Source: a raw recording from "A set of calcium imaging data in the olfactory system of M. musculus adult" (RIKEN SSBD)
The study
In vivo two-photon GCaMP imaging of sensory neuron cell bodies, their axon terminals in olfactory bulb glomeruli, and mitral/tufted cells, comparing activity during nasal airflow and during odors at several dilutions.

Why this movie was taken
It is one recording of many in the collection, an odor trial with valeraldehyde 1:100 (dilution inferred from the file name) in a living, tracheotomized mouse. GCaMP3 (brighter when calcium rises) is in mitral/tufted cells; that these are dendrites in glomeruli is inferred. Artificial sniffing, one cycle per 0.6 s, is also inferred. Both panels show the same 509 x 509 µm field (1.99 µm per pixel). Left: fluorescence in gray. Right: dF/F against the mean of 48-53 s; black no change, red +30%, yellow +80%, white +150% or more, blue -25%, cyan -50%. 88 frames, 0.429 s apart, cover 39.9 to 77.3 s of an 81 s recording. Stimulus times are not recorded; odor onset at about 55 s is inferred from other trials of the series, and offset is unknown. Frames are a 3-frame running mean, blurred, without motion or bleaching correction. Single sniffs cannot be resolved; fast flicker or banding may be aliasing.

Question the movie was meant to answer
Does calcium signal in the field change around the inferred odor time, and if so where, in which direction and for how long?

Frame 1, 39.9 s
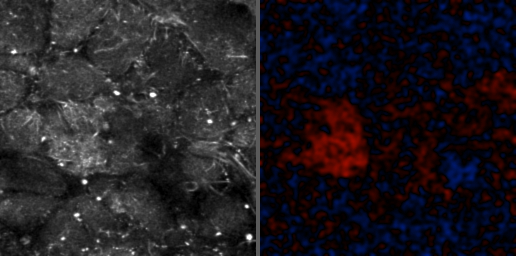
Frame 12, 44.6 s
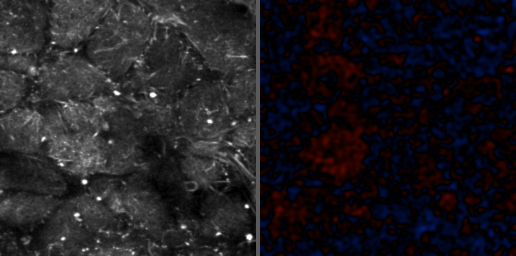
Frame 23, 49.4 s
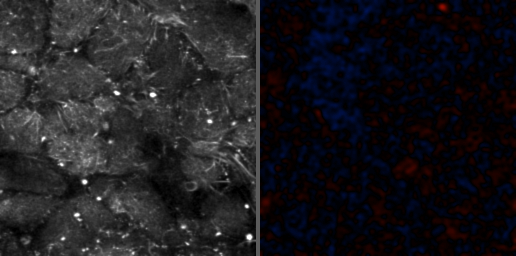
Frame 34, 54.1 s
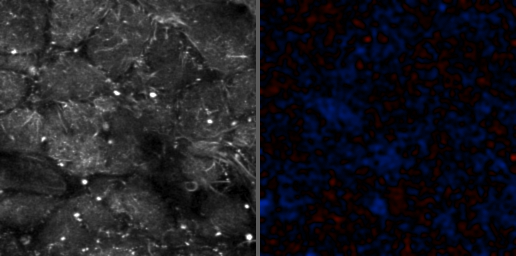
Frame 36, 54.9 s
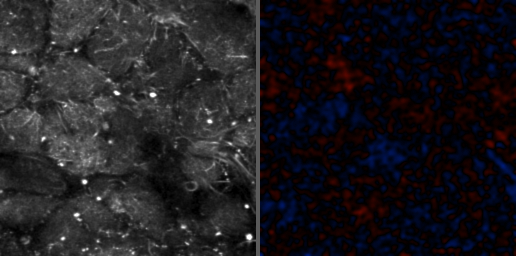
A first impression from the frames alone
Two halves that rise together before odor move in opposite directions after it. Seen: at 39.9 and 42.9 s the raised signal covers most of the territory with one shared edge. During odor the seam-side half forms a sharply bounded dip of about -10 to -15%. From 68.3 s the portion away from the seam is raised, and at 77.3 s the halves are at about +15 to +20% and -14%. Established: tufts in one glomerulus normally share receptor input. Inference: either two abutting glomeruli share airflow drive but differ in odor tuning, or one glomerulus holds tufts under different local inhibition. The early shared fluctuation keeps the second option open and is not explained by simply calling them two glomeruli.

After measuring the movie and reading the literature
Bright patch is probably neighboring glomeruli, not one
A bright patch of mouse olfactory bulb that seemed to be one unit splitting in two during an odor is probably two neighboring glomeruli, because in 3 of 3 trials of the same field its upper and lower parts already fluctuate mostly independently before the odor; no anatomical label was available to prove it.

First, what is missing: no z-stack, cell or axon label, other odor, airflow trace or source text was available. One field of one animal was seen in three trials. That U and D are two glomeruli is therefore inferred.

The first reader saw a bright patch whose parts rose together before odor and moved apart after it, and left open a single glomerulus with differently inhibited tufts. The divergence is real: after 70 s the upper part is +21 to +27% and the lower part -7 to -16% in 3 of 3 trials. During odor the lower part is depressed in 3 of 3, but the upper is clearly raised in only 1 of 3.

The joint rise is largely confined to the first frame or two, and is weak in the lower part in 2 of 3 trials. Raw pre-odor correlations of 0.29-0.60 fall to -0.08 to 0.21 without those frames and trend. Patches 36 um apart correlate at 0.16-0.22 across the seam and 0.83-0.93 inside each part, in 3 of 3 trials. The contrast survives removal of the 0.66 Hz component, and frame differences that undo most of the running-mean smoothing. Pre-odor clustering alone recovers much of the odor boundary (adjusted Rand 0.53-0.59 per trial).

Some measurements weaken this. One single-looking glomerulus (W) has internal correlations of 0.02-0.51, and another (SEg) contains an equally noticeable dark line, so neither low correlation nor the dark seam is proof. The left wedge differs from the lower part after odor in 3 of 3, yet tracks it closely before odor (0.63, the highest pair); I make no claim of a third glomerulus.

Could processing have produced it? The 3-frame mean can inflate or scatter correlations, and aliasing adds shared flicker; neither creates a break at one row, and both were checked. Blur would soften a seam, not make one. Lateral drift is small; axial movement is untested. The excerpt omits 0-39.9 s, so a trial-start transient cannot be excluded as the cause of the early joint rise.

The best reading (~85%) is ordinary: abutting glomeruli with different responses to valeraldehyde and some shared drive, perhaps airflow. Neighboring mitral/tufted glomeruli of mixed sign are known (PMC11908152; PMC8059884), and so is glomerulus-specific basal activity (PMC13116878). Sister cells of one glomerulus can differ (PMC5890244), so a split glomerulus stays possible. What causes the dip and the later rise is untested. Nothing substantial is left as new.

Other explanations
(a) One glomerulus with tufts under different local inhibition: ~10%. For: shared frame-1 rise, both parts carry the 0.66 Hz line, sister M/T cells can differ (PMC5890244), and W shows that a single-looking unit can have low internal correlation. Against: U and D each are internally coherent with a sharp break at the seam in 3 of 3.
(b) Movement or focus artefact: ~3%. Lateral drift within the main movie is <=0.55 px and has negligible measured effect; the seam repeats in V1, displaced by 2.8 px. Axial movement was not testable.
(c) Early rise as trial-start transient or airflow onset: open for frames 1-2; not field-wide, since W is near 0 and NB negative in 3 of 3. 0-39.9 s is not in the files.
(d) Out-of-focus signal from excited neighbors may change amplitudes, including U during odor; an added positive signal would not by itself produce D's decrease. Not measured.

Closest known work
Nearest: PMC11908152 (opened, passages read): two-photon M/T glomeruli, with excited and suppressed glomeruli in one field and different response types in neighboring pixels. Differs: awake mice, concentration series. Left over: only this pair's pre-odor independence at a seam, in one field.
PMC8059884 (opened, passages): suppressive M/T calcium responses under anesthesia too; different courses between glomeruli for one odor.
PMC13116878 (opened, passages): glomerulus-specific basal activity, partly airflow-evoked; awake.
PMC5890244 (opened, passages): sister M/T cells of one glomerulus differ; electrophysiology, no spatial territories.
PMC3610170 (opened, passages): M/T glomerular imaging and sniffing; background.
PMC8270923 (not opened, search abstract only): presynaptic activity within Xenopus glomeruli.

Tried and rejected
Raw U-D correlation (0.29, 0.60, 0.49) was set aside after removing frames 1-2 and trend. Detrended U-D during odor is -0.16, 0.22, 0.52 and after odor -0.44, 0.06, -0.12: no consistent relation, and one positive value against independence. Raw odor-period U-D r is 0.73 and 0.75 in V2 and V3, which fits shared slow recovery. Cross-trial U-D values span -0.32 to 0.44, so small r carries no weight; the claim rests on the contrast with within-part values. Single-trial k=3 clustering agreed less (0.32-0.46) and k=4 was unstable. A ~0.1-cycle U-D lag at 0.66 Hz was not used: it needs assumed scan direction and sniff rate. My first submission called a third glomerulus 'probable' and the dark line 40-45%; both are narrowed after a check.

